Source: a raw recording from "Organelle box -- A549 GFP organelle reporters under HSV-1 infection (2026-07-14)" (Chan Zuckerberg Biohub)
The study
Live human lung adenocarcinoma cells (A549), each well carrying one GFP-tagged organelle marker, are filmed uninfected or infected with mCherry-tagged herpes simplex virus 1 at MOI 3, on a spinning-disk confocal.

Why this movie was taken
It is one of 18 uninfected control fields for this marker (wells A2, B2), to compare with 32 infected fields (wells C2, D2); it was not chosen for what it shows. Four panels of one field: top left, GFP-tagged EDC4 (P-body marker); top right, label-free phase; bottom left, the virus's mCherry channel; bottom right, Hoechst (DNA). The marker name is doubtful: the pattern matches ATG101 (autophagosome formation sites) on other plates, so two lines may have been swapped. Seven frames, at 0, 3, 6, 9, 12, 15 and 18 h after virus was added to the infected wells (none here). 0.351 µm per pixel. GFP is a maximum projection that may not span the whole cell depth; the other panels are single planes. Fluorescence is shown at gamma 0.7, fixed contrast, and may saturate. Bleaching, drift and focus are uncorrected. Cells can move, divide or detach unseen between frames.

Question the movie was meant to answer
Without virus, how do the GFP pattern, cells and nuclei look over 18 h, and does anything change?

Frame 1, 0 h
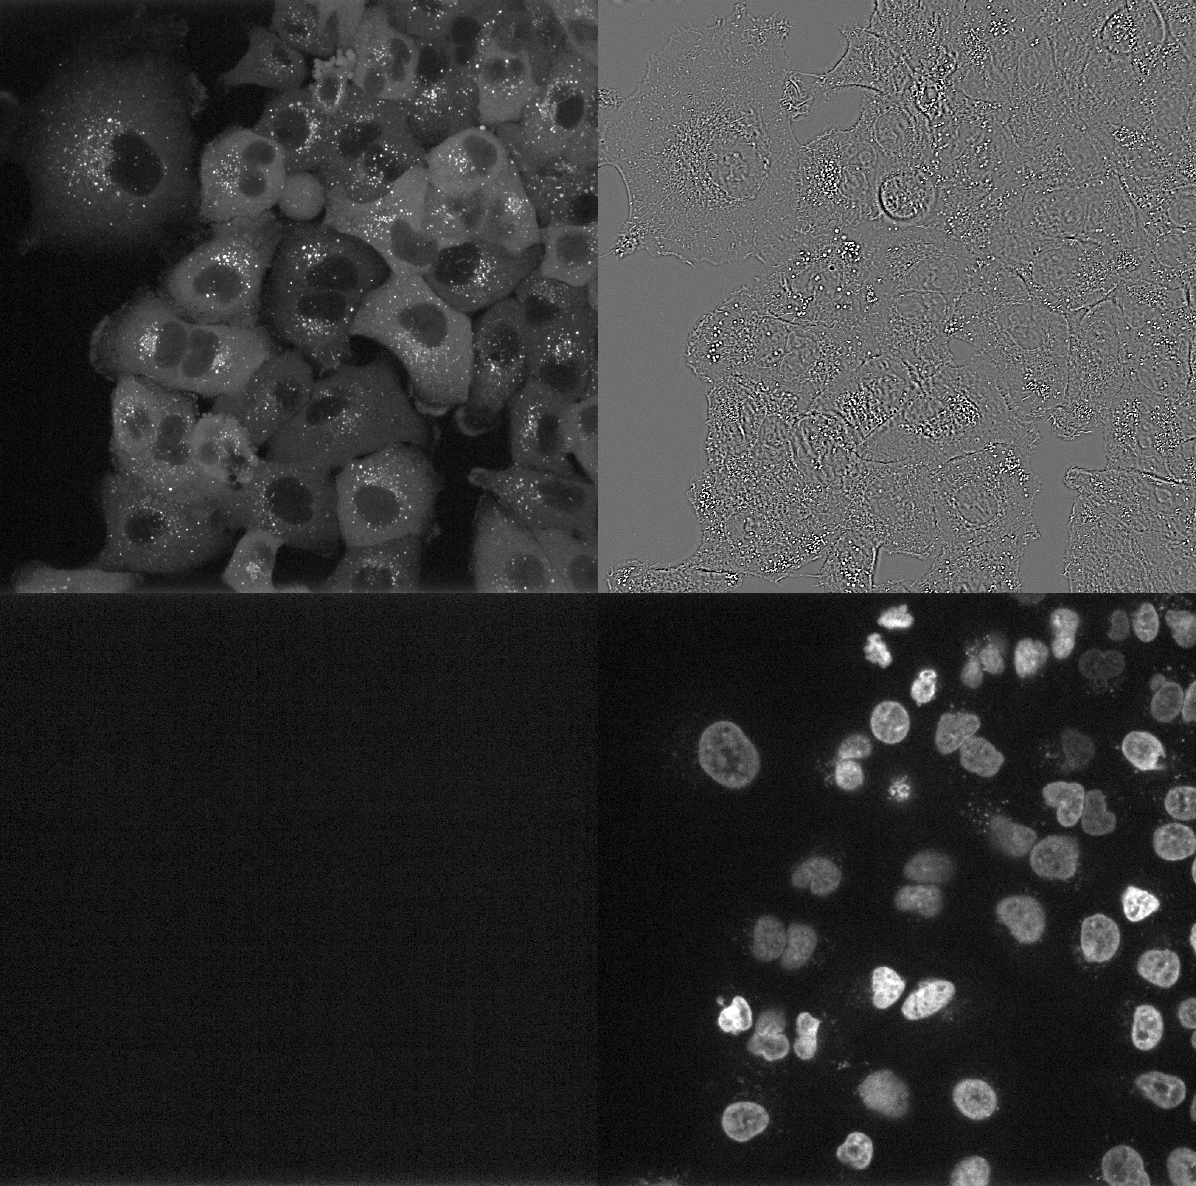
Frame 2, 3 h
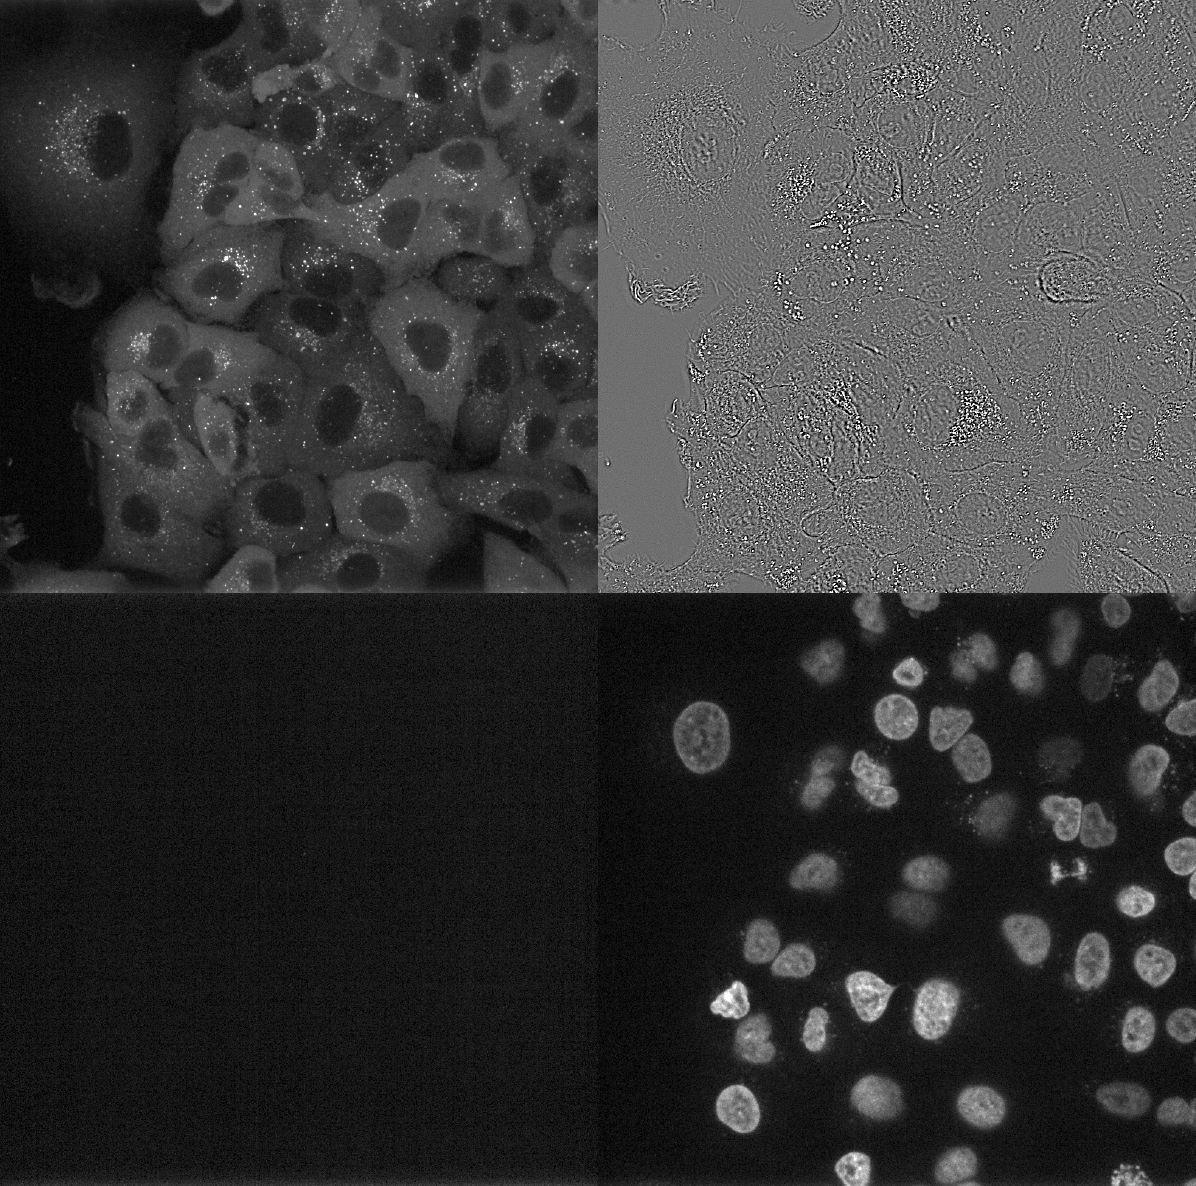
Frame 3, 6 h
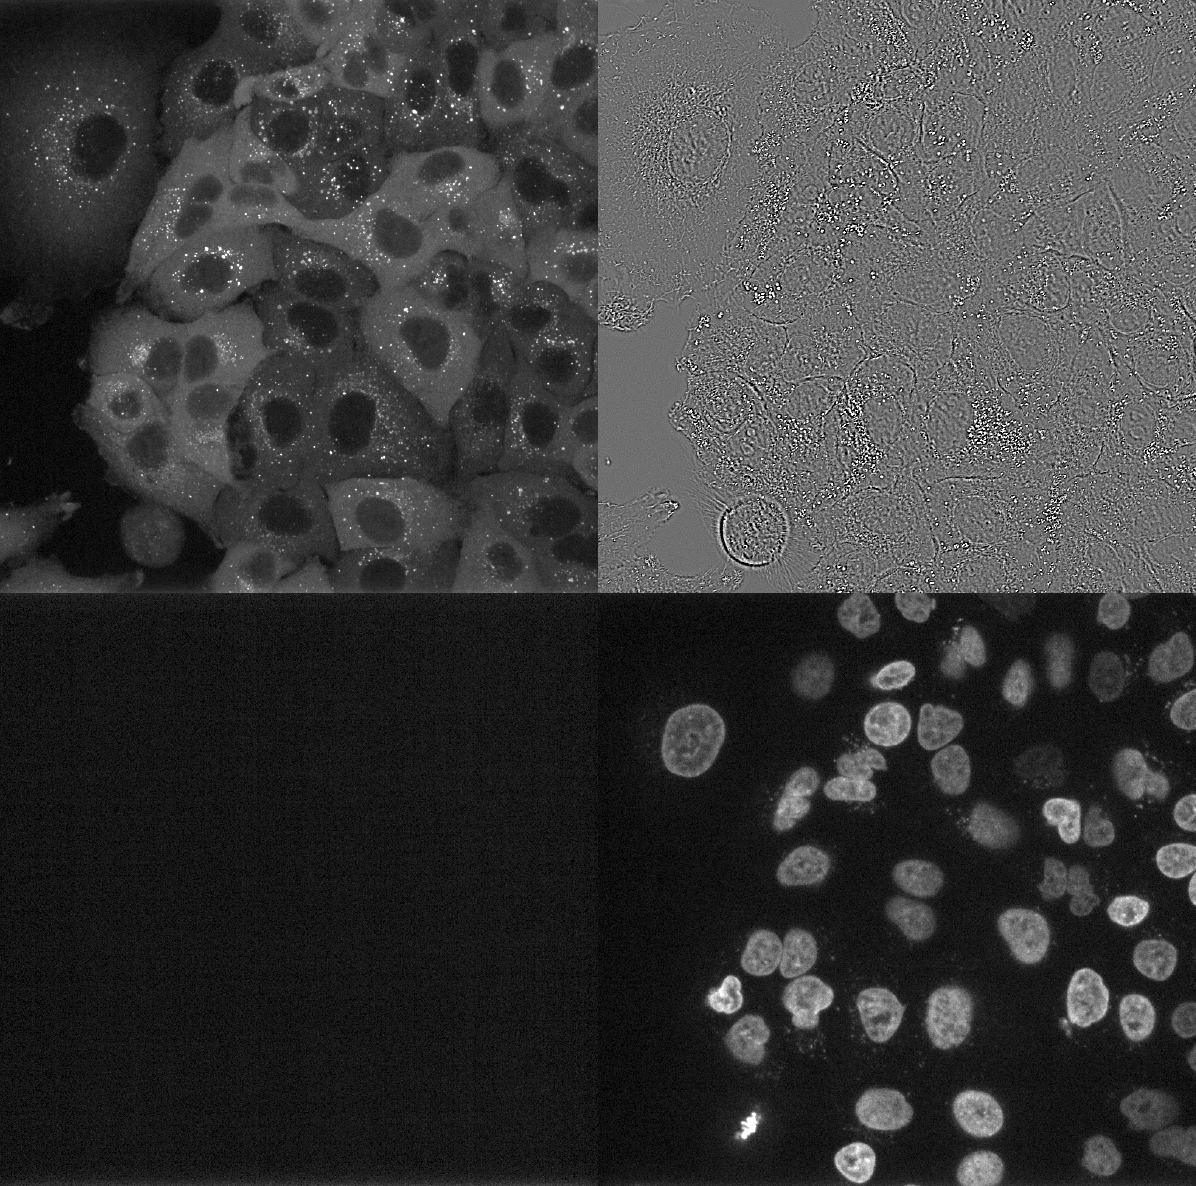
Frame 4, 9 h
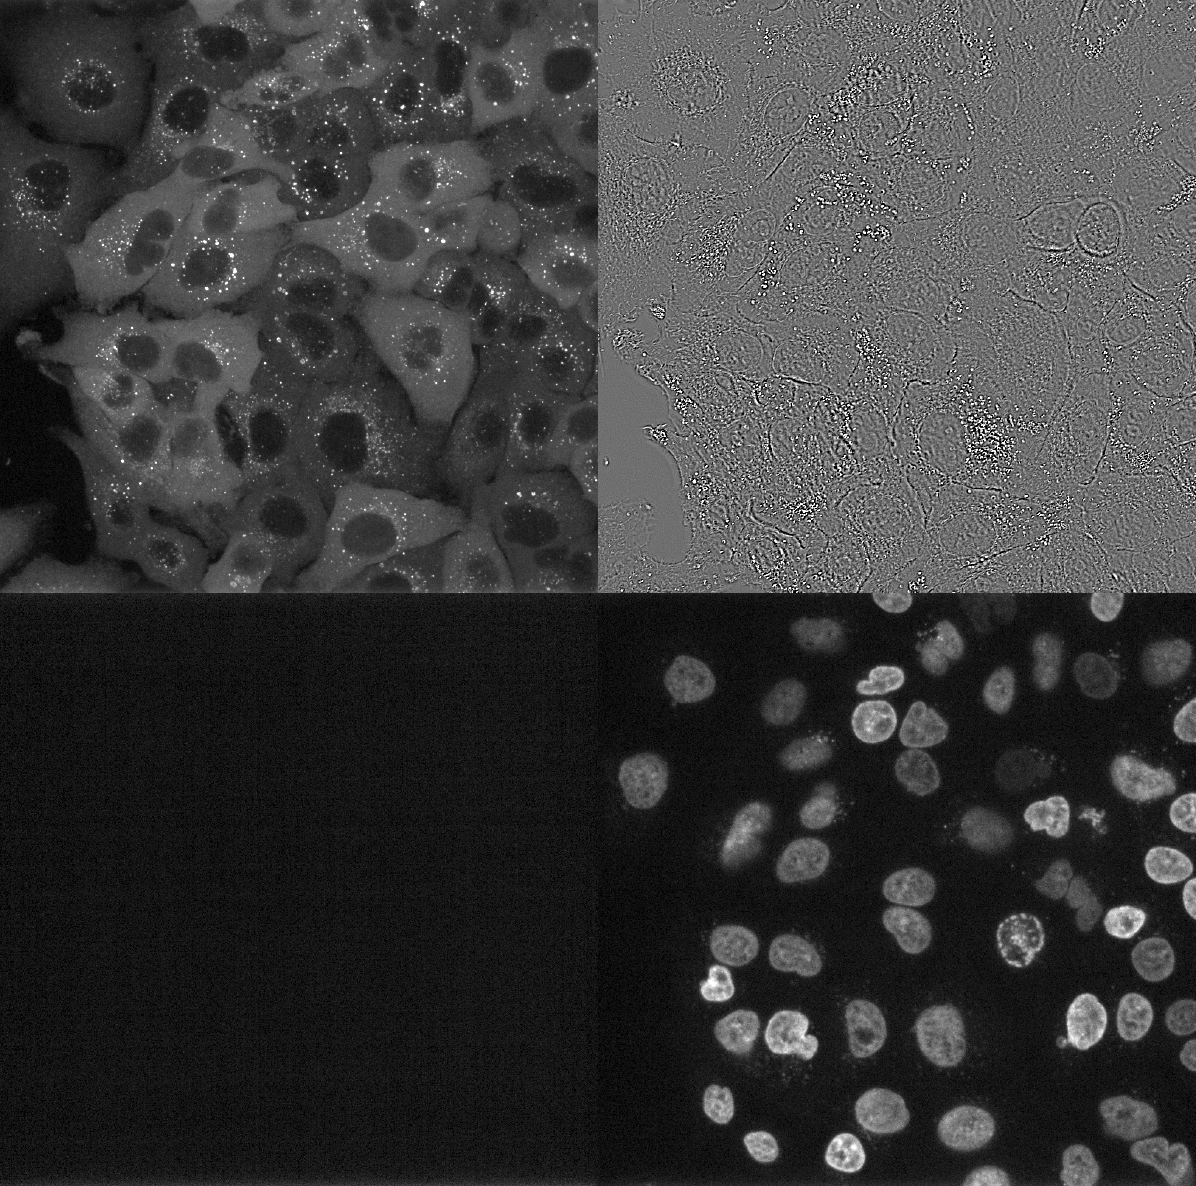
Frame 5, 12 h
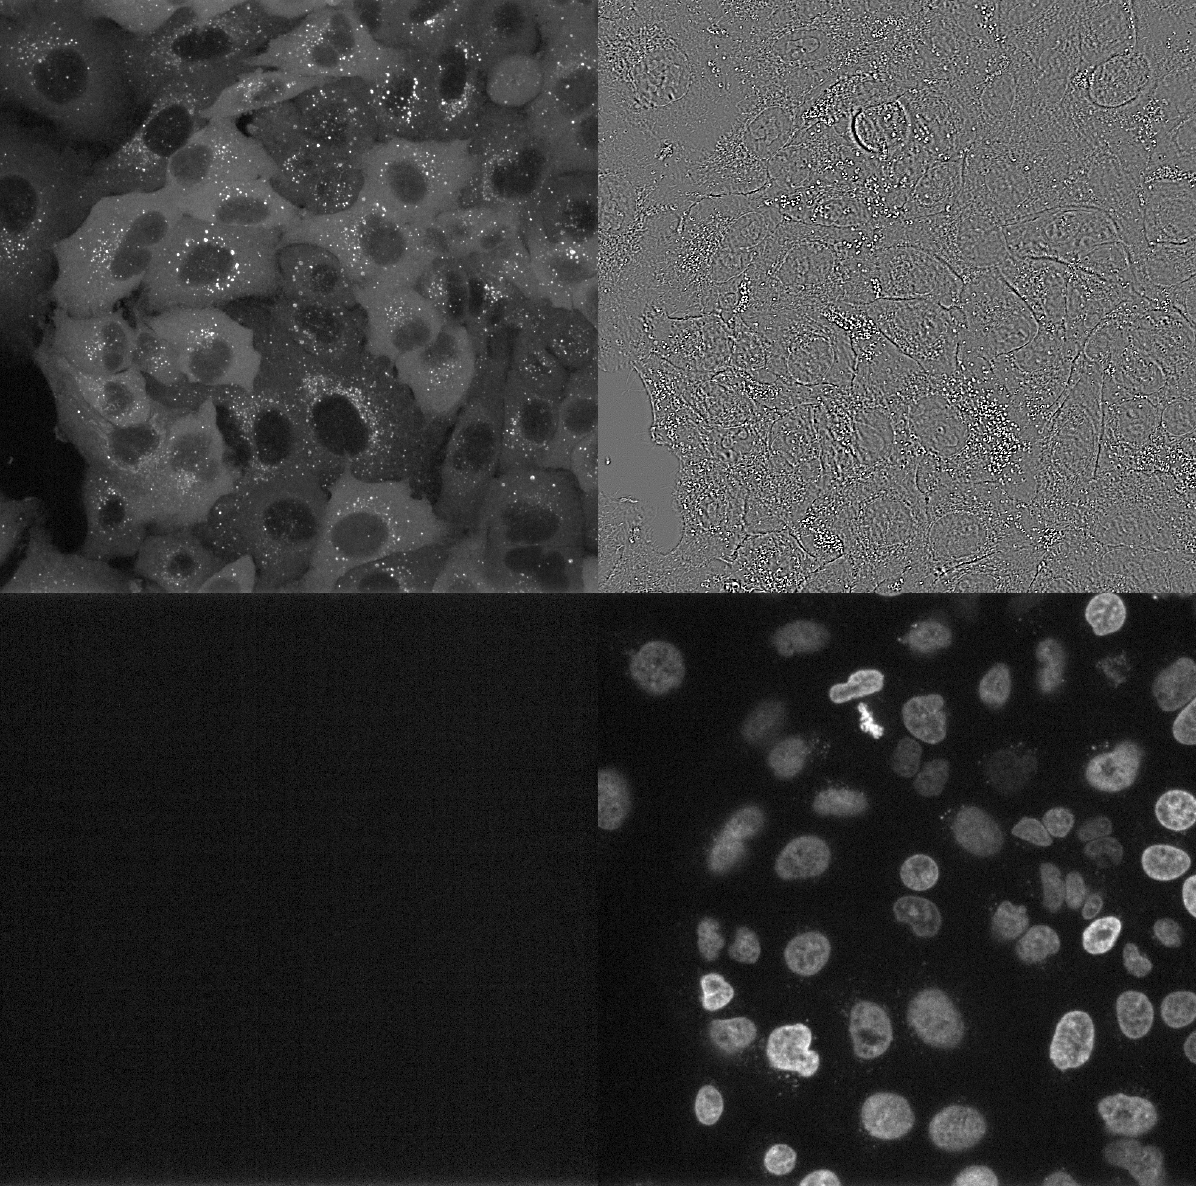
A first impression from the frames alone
Probable chromatin bridge followed by fusion of the sister cells into one binucleate cell. Seen: two bright, closely paired nuclei have a GFP border between them at 0 h. At 3 h one is drawn to a point, with a faint DNA thread arching toward the other. They enlarge, round up, then touch or overlap at 15-18 h, with one band of puncta over both and no clear border. Known: persistent chromatin bridges can make abscission fail, giving binucleate cells. Inference: the cells may have regressed more than 9 h after the bridge was visible, which would be late and would show one route by which this line makes giant polyploid cells. Overlap of two separate cells in a crowded sheet is the main alternative.

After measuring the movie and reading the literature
DNA thread joins two nuclei; fusion unproven
In one uninfected culture, a faint DNA thread probably joined two neighbouring cells at 3 h and their nuclei touched at 15-18 h, but these images cannot show whether the two became one cell, because known separate cells can look just as borderless.

The merging of these two cells is not shown. It needs a membrane marker, a z-stack or the next mitosis, and none is available. What can be kept is narrower: one pair of nuclei, in one of seven frames, with a probable DNA thread between them.

When a dividing cell fails to separate its chromosomes, DNA can stay stretched between the daughters. They may cut it, keep it, or fall back into one cell with two nuclei. The first reader proposed the last outcome.

At 3 h the left nucleus is pulled to a point, and a thin line arches from it to its neighbour. My first test (0 of 2,000 background paths) was too generous, because nuclear haze brightened the path ends. With the ends removed and the shape fixed, 6 of 3,000 background windows match the thread, and 3 of 123 hazy ones. A search on the inner half of the path gave 23 of 2,000, and other gaps between nuclei often scored as high. The tapered nucleus and unbroken curve still make a bridge likely, about 85%. A thread at 6 h is not shown. Both nuclei are small and bright at 0 h and enlarge together, so they are probably sisters; their division was not filmed.

The nuclei part to 27.1 µm at 9 h and return to 15.6 µm at 18 h, in contact from 15 h. By eye a dark GFP border at 3 h fades and is gone from 12 h, and puncta span both nuclei. Neither nucleus is veiled by another cell's cytoplasm. This fits fusion.

Other measurements do not support it. Border coverage is 0.62 at 9 h and 0.61 at 18 h, not a steady loss, and mid-gap valleys are already within the null at 6 h. Recent daughters in the same field score 0.21 and 0.32; a giant cell that looks binucleate scores 0.10-0.67. The measure cannot tell one cell from two. One touching pair without an evident border later divided at different times, as two cells would, although its score was higher than the target's. Phase keeps a line at the contact. The maximum projection could hide a slanted border, and single-plane Hoechst could lose the thread or make nuclei seem to touch.

I put fusion at about 40% and two pressed cells at about 45%. Any causal role of the bridge is untested. Three other control movies showed no second case by eye, but the automated search failed its positive control.

PMC3343085 already reports bridged human epithelial cells becoming binucleate 4.6-12.0 h after anaphase onset. At most, one spontaneous A549 example is left as new.

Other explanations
1. Two separate cells pressed together in a filling sheet, about 45%. For: daughters of recent divisions score 0.32 (pair C, 18 h) and 0.21 (pair D, 18 h), as low as the target. Pair A showed no evident border by eye at 0-6 h, yet its left nucleus divided between 9 and 12 h and its right between 12 and 15 h, as separate cells would; pair B's upper nucleus rounded at 12 h while the lower stayed oval. Against: pairs A and B scored 0.53-0.91, mostly above the target at 12-15 h, so they are counterexamples by eye, not by score; and neither target nucleus is veiled.
2. Cytoplasm never fully separated (an opening kept by the bridge), about 10%. Against: the 3 h border spans nearly the whole gap.
3. The thread is noise or haze, about 10-15%: 3 of 123 hazy windows and 23 of 2,000 inner paths match it. Against: it starts at the tip of a tapered nucleus and is continuous.
4. Fusion of unrelated cells, under 5%.

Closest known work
Nearest: PMC3343085 (opened, passages read). Same: human epithelial cells with chromatin bridges, furrow regression to binucleate cells 4.6-12.0 h after anaphase onset (3 of 14 long-tracked cells), nuclear strings still present at 21.3 h. Differs: mammary cells with telomere damage or bleomycin, H2B-GFP, minutes between frames in its short recordings; here untreated A549 at 3 h steps. Left as new: at most one possible spontaneous A549 example.
PMC8699595 (opened, passages read): review; furrow regression and tetraploidy as an outcome of unresolved bridges.
PMC8160109 (opened, passages read): review; failed bridge removal causes cytokinesis failure; cites Steigemann 2009, not opened.
PMC11090133 (not opened, search abstract): late cytokinetic regression in human hepatocytes.
PMC5192180 (not opened, search abstract): abscission checkpoint failure gives binucleate cells.
Two searches naming A549 found no A549 report.

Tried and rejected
- Path test for the thread: 0 of 2,000, but inflated by haze at the ends; replaced by checks, which are weaker.
- Minimum-cost border tracing: always finds some dip; dropped.
- Valley filter: 3 h mid-gap 5.9 exceeds the null 95th percentile 4.7; 6-12 h mid-gap values are within the null. The 15 h top value of 10.0 probably comes from puncta or another cell's edge (inferred).
- Border coverage: does not separate one cell from two.
- Automated thread search: missed the known thread.
- Integrated DNA: single plane, gamma-coded, partly saturated at 0 h (3.5% and 1.2% of pixels); not used for ploidy. The link to giant polyploid cells is untested.
- Artefacts: Hoechst is one plane, so the thread could leave focus and vanish without breaking, and nuclei at different depths could appear to touch. GFP is a maximum projection, which can hide a slanted or overlapped border and so could by itself produce the apparent merger. Gamma 0.7 lifts faint signal but does not draw a line. The 3 h interval hides the division.
- No infected movie opened, since infection can itself change cell contacts.

